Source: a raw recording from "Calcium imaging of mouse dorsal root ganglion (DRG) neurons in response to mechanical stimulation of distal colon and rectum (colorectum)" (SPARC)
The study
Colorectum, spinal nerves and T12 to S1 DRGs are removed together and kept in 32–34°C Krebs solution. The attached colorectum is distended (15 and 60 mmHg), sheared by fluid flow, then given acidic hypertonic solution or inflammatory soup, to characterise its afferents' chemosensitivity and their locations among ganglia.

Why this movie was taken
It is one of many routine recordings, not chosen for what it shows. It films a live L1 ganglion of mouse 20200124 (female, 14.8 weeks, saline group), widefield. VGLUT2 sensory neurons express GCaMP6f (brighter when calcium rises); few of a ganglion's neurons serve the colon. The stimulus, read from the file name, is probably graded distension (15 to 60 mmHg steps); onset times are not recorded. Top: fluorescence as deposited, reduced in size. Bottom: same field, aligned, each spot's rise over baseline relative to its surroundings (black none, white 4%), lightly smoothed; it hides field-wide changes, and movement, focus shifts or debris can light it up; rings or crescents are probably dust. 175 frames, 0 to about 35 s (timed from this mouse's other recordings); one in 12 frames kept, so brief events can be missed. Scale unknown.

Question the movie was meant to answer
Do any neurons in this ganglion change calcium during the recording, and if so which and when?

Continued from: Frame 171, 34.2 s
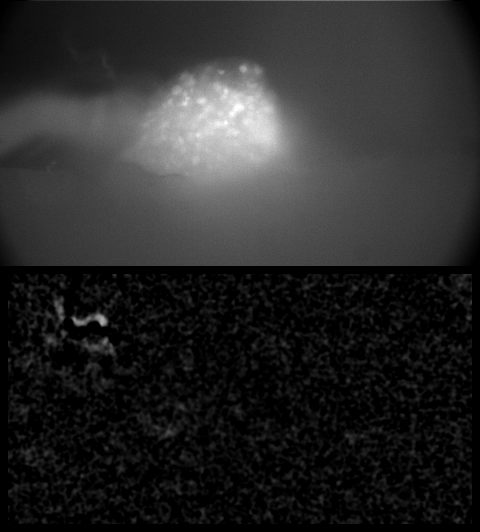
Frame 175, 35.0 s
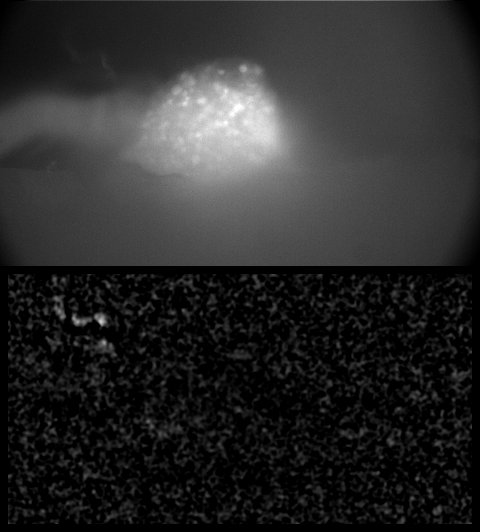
The L1 neurons end the recording at 35.0 s without a convincing recruited afferent. The haze over the lower-left cell bodies lasts to the end at about the level of the flicker and never condenses into a soma; it belongs to the tissue's resting position. A faint flat patch over the upper ganglion appears only in the last frame, where the flicker is stronger throughout, probably because less smoothing over time is possible at the end, so it does not count as a response. The loose strand holds its place while the nerve-edge patch beside it shrinks, and no further pull is seen.

Across these 35 s, the preparation was pulled four times, at about 4.2 to 9.3, 11.1 to 15.9, 17.4 to 22.5 and 24.1 to 29.0 s, almost certainly the steps of colonic distension. No visible neuron brightened with any of them. Stretch-sensitive colonic afferents were therefore absent from the well-resolved cells, or their spikes did not load the soma. Splanchnic afferents, which enter the cord at thoracolumbar levels including L1, are often high-threshold nociceptors (PMC12401814), but even the last step recruited none detectably. Weak or deep activity, or a rise shared by all neurons, could still have been missed.

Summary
This L1 ganglion holds sensory cell bodies whose axons link peripheral targets to the spinal cord. In colonic afferents, wall stretch is known to trigger spikes; if these invade the soma, calcium enters and GCaMP6f brightens. Here the somata stayed quiet from 0 to 35.0 s, with none filling in as a spot that rose and decayed.

The preparation itself was pulled four times, at about 4.2 to 9.3, 11.1 to 15.9, 17.4 to 22.5 and 24.1 to 29.0 s. During each pull the ganglion and nerve dimmed together by an amount that grew from about 0.8 to 2.4%, held, then brightened together on release. A loose strand beside the nerve jerked at each onset and recoiled. In the last three pulls faint patches lit the nerve's borders but not its length, so displacement or defocus is likelier than axonal calcium. Four steps of about 5 s match the 15, 30, 45 and 60 mmHg protocol published for a similar preparation (PMC6513768). Two other distension recordings of this ganglion show the same four growing steps, and its mucosal-flow recording at this level does not. The pulls are therefore almost certainly the distension steps, transmitted along the nerve. Arcs over the ganglion, clearest from 24.1 to 28.8 s, were displaced dust.

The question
No visible neuron showed a convincing calcium change, so there is no cell or time to report. The movie answers the question well for well-resolved somata. None brightened in step with any of the four pulls, although a rise of about 1.5% sustained through a step, or a single 3% transient, would usually have stood out from the flicker. In a T12 ganglion of another mouse, several neurons did brighten in roughly 5 s plateaus about 6.5 s apart, so such responses are detectable in recordings of this kind. The frames at 7.8, 13.9, 20.9 and 27.0 s fall within the four steps and show no filled soma. Weak or deep activity, or a rise shared by all neurons, cannot be excluded, and the pressures are inferred from the order of the steps. Silence could mean no stretch-sensitive colonic afferents in view, a failure of spikes to load the soma, or poor neuronal responsiveness. It does not show that L1 lacks colonic afferents.

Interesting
1. The ganglion's own movement records the stimulus. Four growing shifts at about 6.6 s intervals, with no fifth, fit stepped distension pulling on the nerve, not perfusion pulses or spontaneous contraction. I am confident of the four shifts and fairly confident of their cause. A simultaneous luminal pressure trace would settle it.

2. Some somata stayed much brighter than their neighbours throughout. They could express more GCaMP6f, lie shallower, or hold high resting calcium, perhaps from dissection injury. The difference is clear; its cause is not. Minimum and maximum calcium calibration of each cell, optical sectioning and a viability dye would test this.

3. A faint haze over the lower-left cell bodies was present at rest and faded during every pull. It follows tissue position, so a neural source is unlikely. The shared dimming could also hide a small calcium rise common to many neurons. A calcium-insensitive marker imaged alongside GCaMP6f, or distension with the nerve cut, would separate movement from calcium.

